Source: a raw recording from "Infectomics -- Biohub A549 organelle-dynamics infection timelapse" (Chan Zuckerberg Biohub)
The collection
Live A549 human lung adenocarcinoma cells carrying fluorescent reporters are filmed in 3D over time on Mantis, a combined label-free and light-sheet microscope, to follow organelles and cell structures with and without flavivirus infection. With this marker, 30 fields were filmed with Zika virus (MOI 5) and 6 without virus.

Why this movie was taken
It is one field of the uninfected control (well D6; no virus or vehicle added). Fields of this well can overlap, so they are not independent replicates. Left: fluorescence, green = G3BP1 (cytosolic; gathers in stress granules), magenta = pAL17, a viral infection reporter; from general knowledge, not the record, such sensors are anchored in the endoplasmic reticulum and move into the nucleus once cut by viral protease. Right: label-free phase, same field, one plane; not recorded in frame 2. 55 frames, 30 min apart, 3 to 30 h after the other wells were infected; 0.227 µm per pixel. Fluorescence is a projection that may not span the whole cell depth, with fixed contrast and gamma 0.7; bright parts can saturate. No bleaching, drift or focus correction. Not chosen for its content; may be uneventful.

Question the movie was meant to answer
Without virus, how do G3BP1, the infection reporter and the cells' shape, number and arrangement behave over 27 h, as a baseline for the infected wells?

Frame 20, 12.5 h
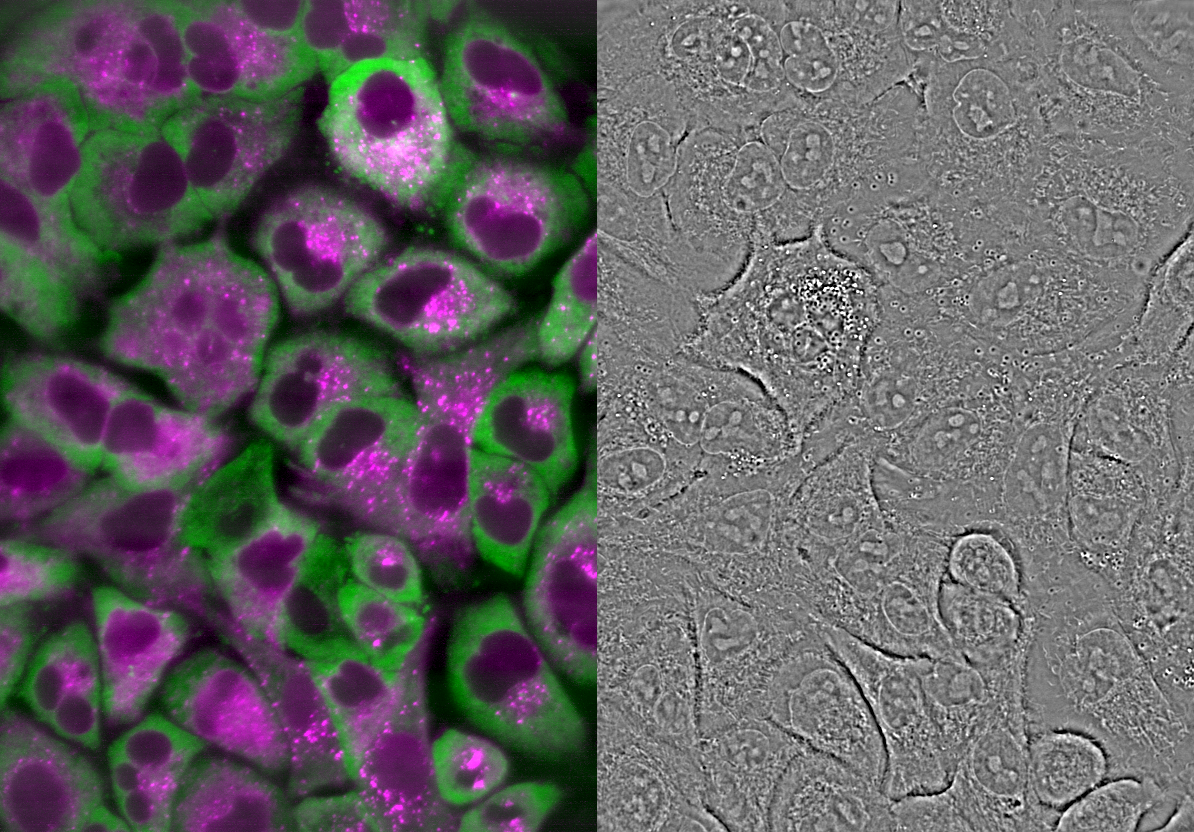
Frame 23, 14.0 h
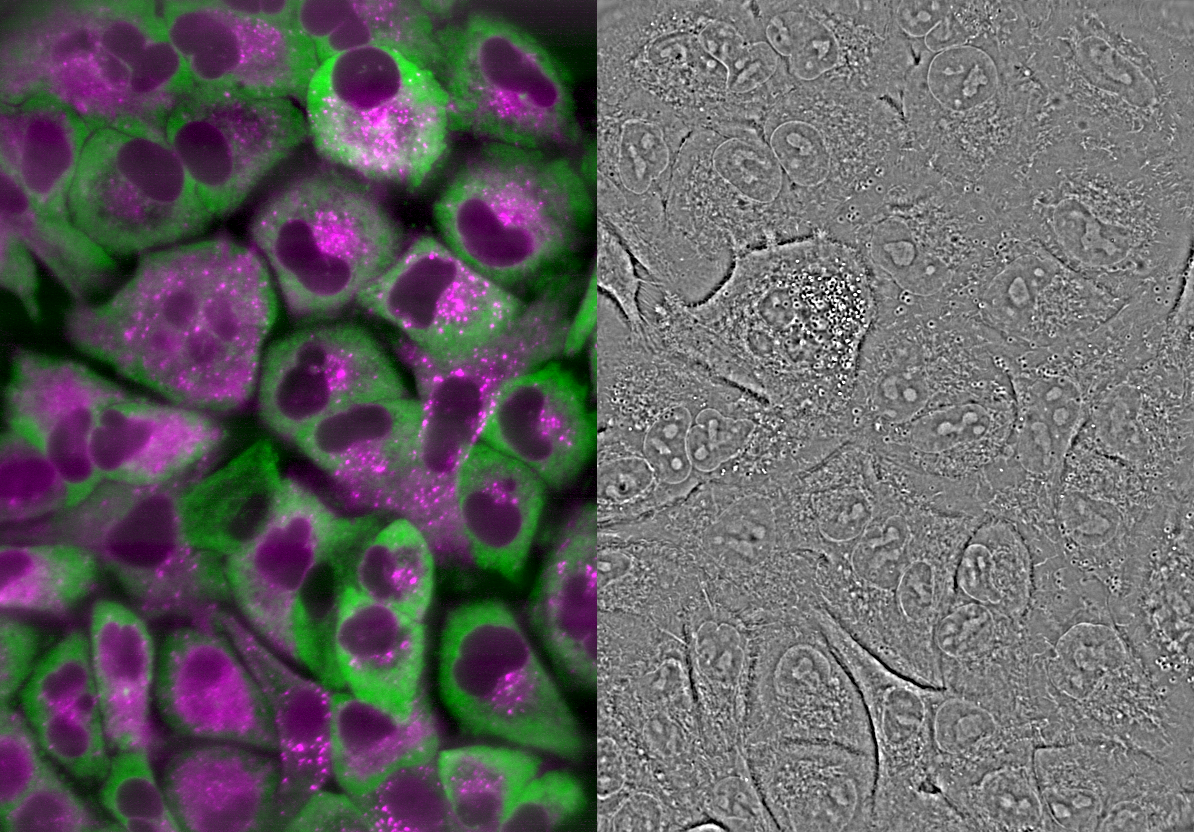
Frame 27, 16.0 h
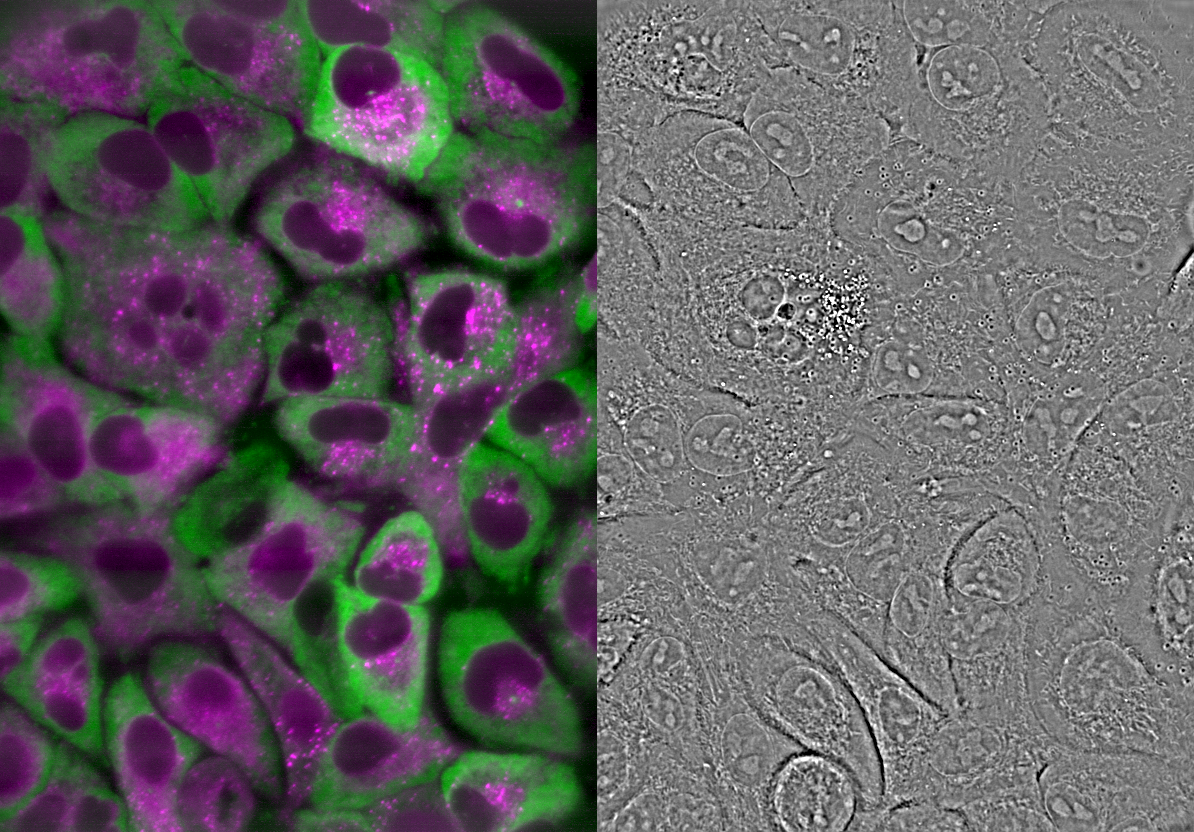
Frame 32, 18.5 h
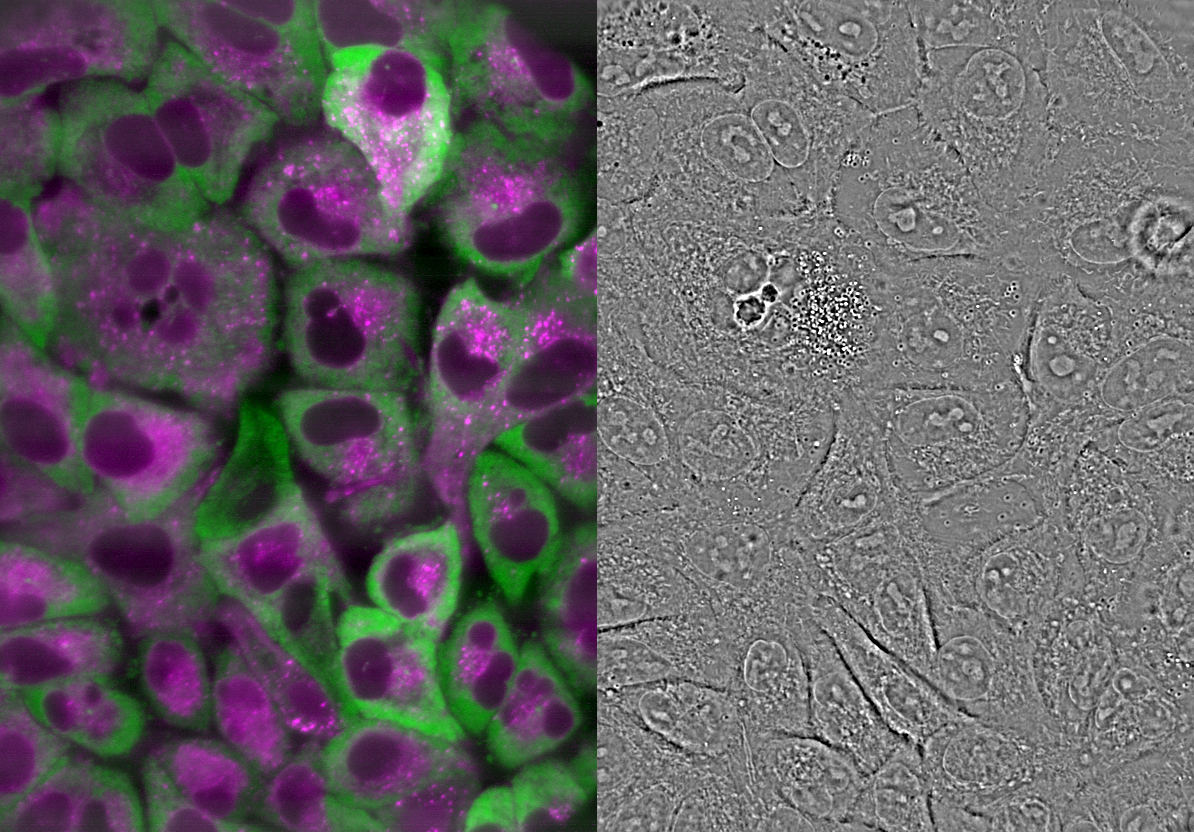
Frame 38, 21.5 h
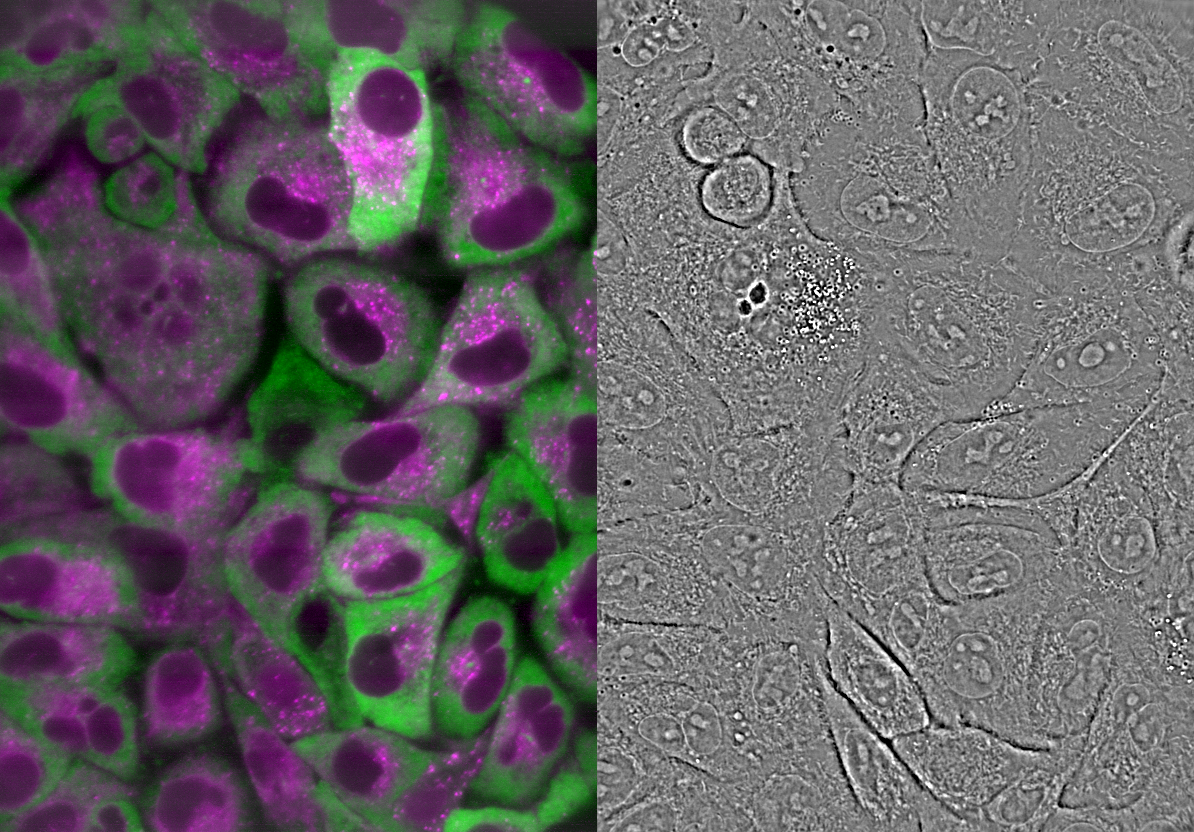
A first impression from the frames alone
A single long-lived G3BP1 focus in the nuclear hollow, lost before mitosis. A single G3BP1 spot sits inside the pAL17 cluster beside the nucleus from about 11 h to 22.5 h and fades before that cell divides at 24.5 h. Classical stress granules are usually multiple, scattered and shorter lived. I infer either recruitment near the centrosome or Golgi, an aggregate of overexpressed reporter held there, or autofluorescent or lysosomal material. It matters as a constitutive G3BP1 focus that granule counts in infected wells would pick up.

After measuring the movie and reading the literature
A lasting G3BP1 dot beside the nucleus
In some uninfected lung cancer cells a stress-granule marker gathers for hours in one small dot beside the nucleus; in two of the three cells followed to division the dot lasted until just before or into division, and what structure it sits on is untested.

What the dot is cannot be settled here: there is no centrosome marker, untagged cell or empty green channel. Its existence is clear. An uninfected A549 cell born at 6.5 h carries one G3BP1 focus in its nuclear hollow, strong in 19 of 24 frames from 11 to 22.5 h, two to three times its surroundings when bright and about a micrometre across. It moves with the cell, is unsaturated and is not mirrored in pAL17. It fades in five frames and is not seen at 23.5-24 h, before division at 24.5 h.

The first reader's rule, loss before mitosis, holds in one of three cells followed. The sister keeps its focus until just before division, and the lower-right cell shows a spot during mitosis. Both lower-right daughters later carry one; inheritance and new formation cannot be separated at 30-minute spacing.

All three uninfected fields measured contain such foci, but they share one well and may overlap. Only about 15-18 of 52 persistent tracks, judged by eye, are isolated juxtanuclear foci; the rest are grooves, edges and cytosol slivers. The controls' 2.6-5.3 strong spots per frame, against 18-40 in infected wells after frame 12, are therefore a mixed background for granule counts, not a count of this body.

The position suggests the centrosome region (about 55%). In an unselected sample in the main movie, 53% of strong spots lie above the 80th local pAL17 percentile, against 7% of weak spots and 17-22% of infected-well granules. The infected comparison used a stricter cut, and the reporter may relocate. Evidence against is real: many cells lack a focus; only one of four mitotic cells viewed has one, never at two poles; and weak spots are more elongated than strong ones, so shape gives no support for centriole pairs. The hand-picked tracks in main come from five cells in two families, which would also fit an aggregate of tagged protein.

The images are projections that may not span the cell. A projection could place a body above or below the hollow into it, merge two spots, or make a spot vanish as the cell changes height; the fading and loss could arise this way. It is unlikely to create a compact spot lasting hours.

The record has no paper. The nearest work opened, PMC8595238, lists other RNA-binding proteins at centrosomes; no text read places G3BP1 there, but the search was short and mostly abstracts. What remains new is a long-lived juxtanuclear reporter focus in some unstressed cells. Pericentrin with antibody to untagged G3BP1 would decide.

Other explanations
1. Aggregate of tagged/overexpressed G3BP1, possibly held at the centrosome (overlaps the best reading), about 35%. For: long life, single body, persists into one mitosis, clustered in two families in main. Against: brightness fluctuates; spots in both daughters.
2. Small stress granule or other RNP body with no centrosome link, about 20%. For: contrast overlaps infected-well granules. Against: usually single, at the pAL17 peak; axes larger (1.05 by 0.72 against 0.77-0.80 by 0.55-0.58 um).
3. Primary cilium or basal body, about 8%. For: rod-like in some frames, appears hours after division. Against: present in one mitotic cell; rods may be groove cytosol.
4. Cytosol in a nuclear groove or thin gap. Explains most of the other detector hits, and perhaps some rod frames; unlikely for the named focus, which is brighter than nearby cytosol and off the nucleus in most frames.
5. Green-only autofluorescent or lysosomal body, about 10%. No red signal or phase body, but not excluded without an untagged cell.
6. Bleed-through, saturation or fixed camera pattern: excluded for the named focus (it moves with its cell).
Percentages overlap and are judgements.

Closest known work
Nearest opened: PMC8595238 (opened in part), a review of mRNAs and RNA-binding proteins at centrosomes (Gle1, HuR, Y14, Ataxin-2, eIF4A, PABP). Same: RNA-binding and translation factors at centrosomes. Differs: the search words 'G3BP' and 'stress granule' brought no passage on them. Left as new: only that a G3BP1 reporter forms a long-lived juxtanuclear focus in some unstressed A549 cells; centrosomal location would be new but is not shown.
PMC6627235 (opened by keyword only): satellite proteome; no match for G3BP, Caprin, stress granule or RNA-binding in the text; its protein tables were not seen.
PMC10830107 (opened by keyword): G3BP1 in A549 with Zika/West Nile virus; no match for 'centrosom'. Same marker and cell line; virus- or dsRNA-induced granules.
PMC12216156 (abstract only): G3BP1/2 condensates in beta cells at fasting glucose; not centrosomal.
PMC7921557 and PMC7921559 (abstracts only): exon-junction complexes and mRNAs at centrosomes/basal bodies; not G3BP1.
PMC8349556 (abstract only): pericentrin granules in late G2; different protein.
A link from the centrosome/Golgi scaffold AKAP350 to stress-granule proteins is recalled from memory; the search did not retrieve that paper, so it is an untested lead.

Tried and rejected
First census with a low threshold and automatic nuclei was too permissive: more spots than nuclei. A median-filter version gave no output. Automatic linking breaks and sometimes jumps (one D6_0007 track ends on a cytosol sliver), so lifetimes and class counts are approximate. Elongation as evidence for centriole pairs was rejected: weak control spots are more elongated (1.73) than strong ones (1.42). Counting all strong spots as this structure was rejected after the gallery. A blind classification, a per-cell frequency and the pAL17 test in the other control fields were not done. D6_0008 was decoded but not measured. The last planned search was refused.

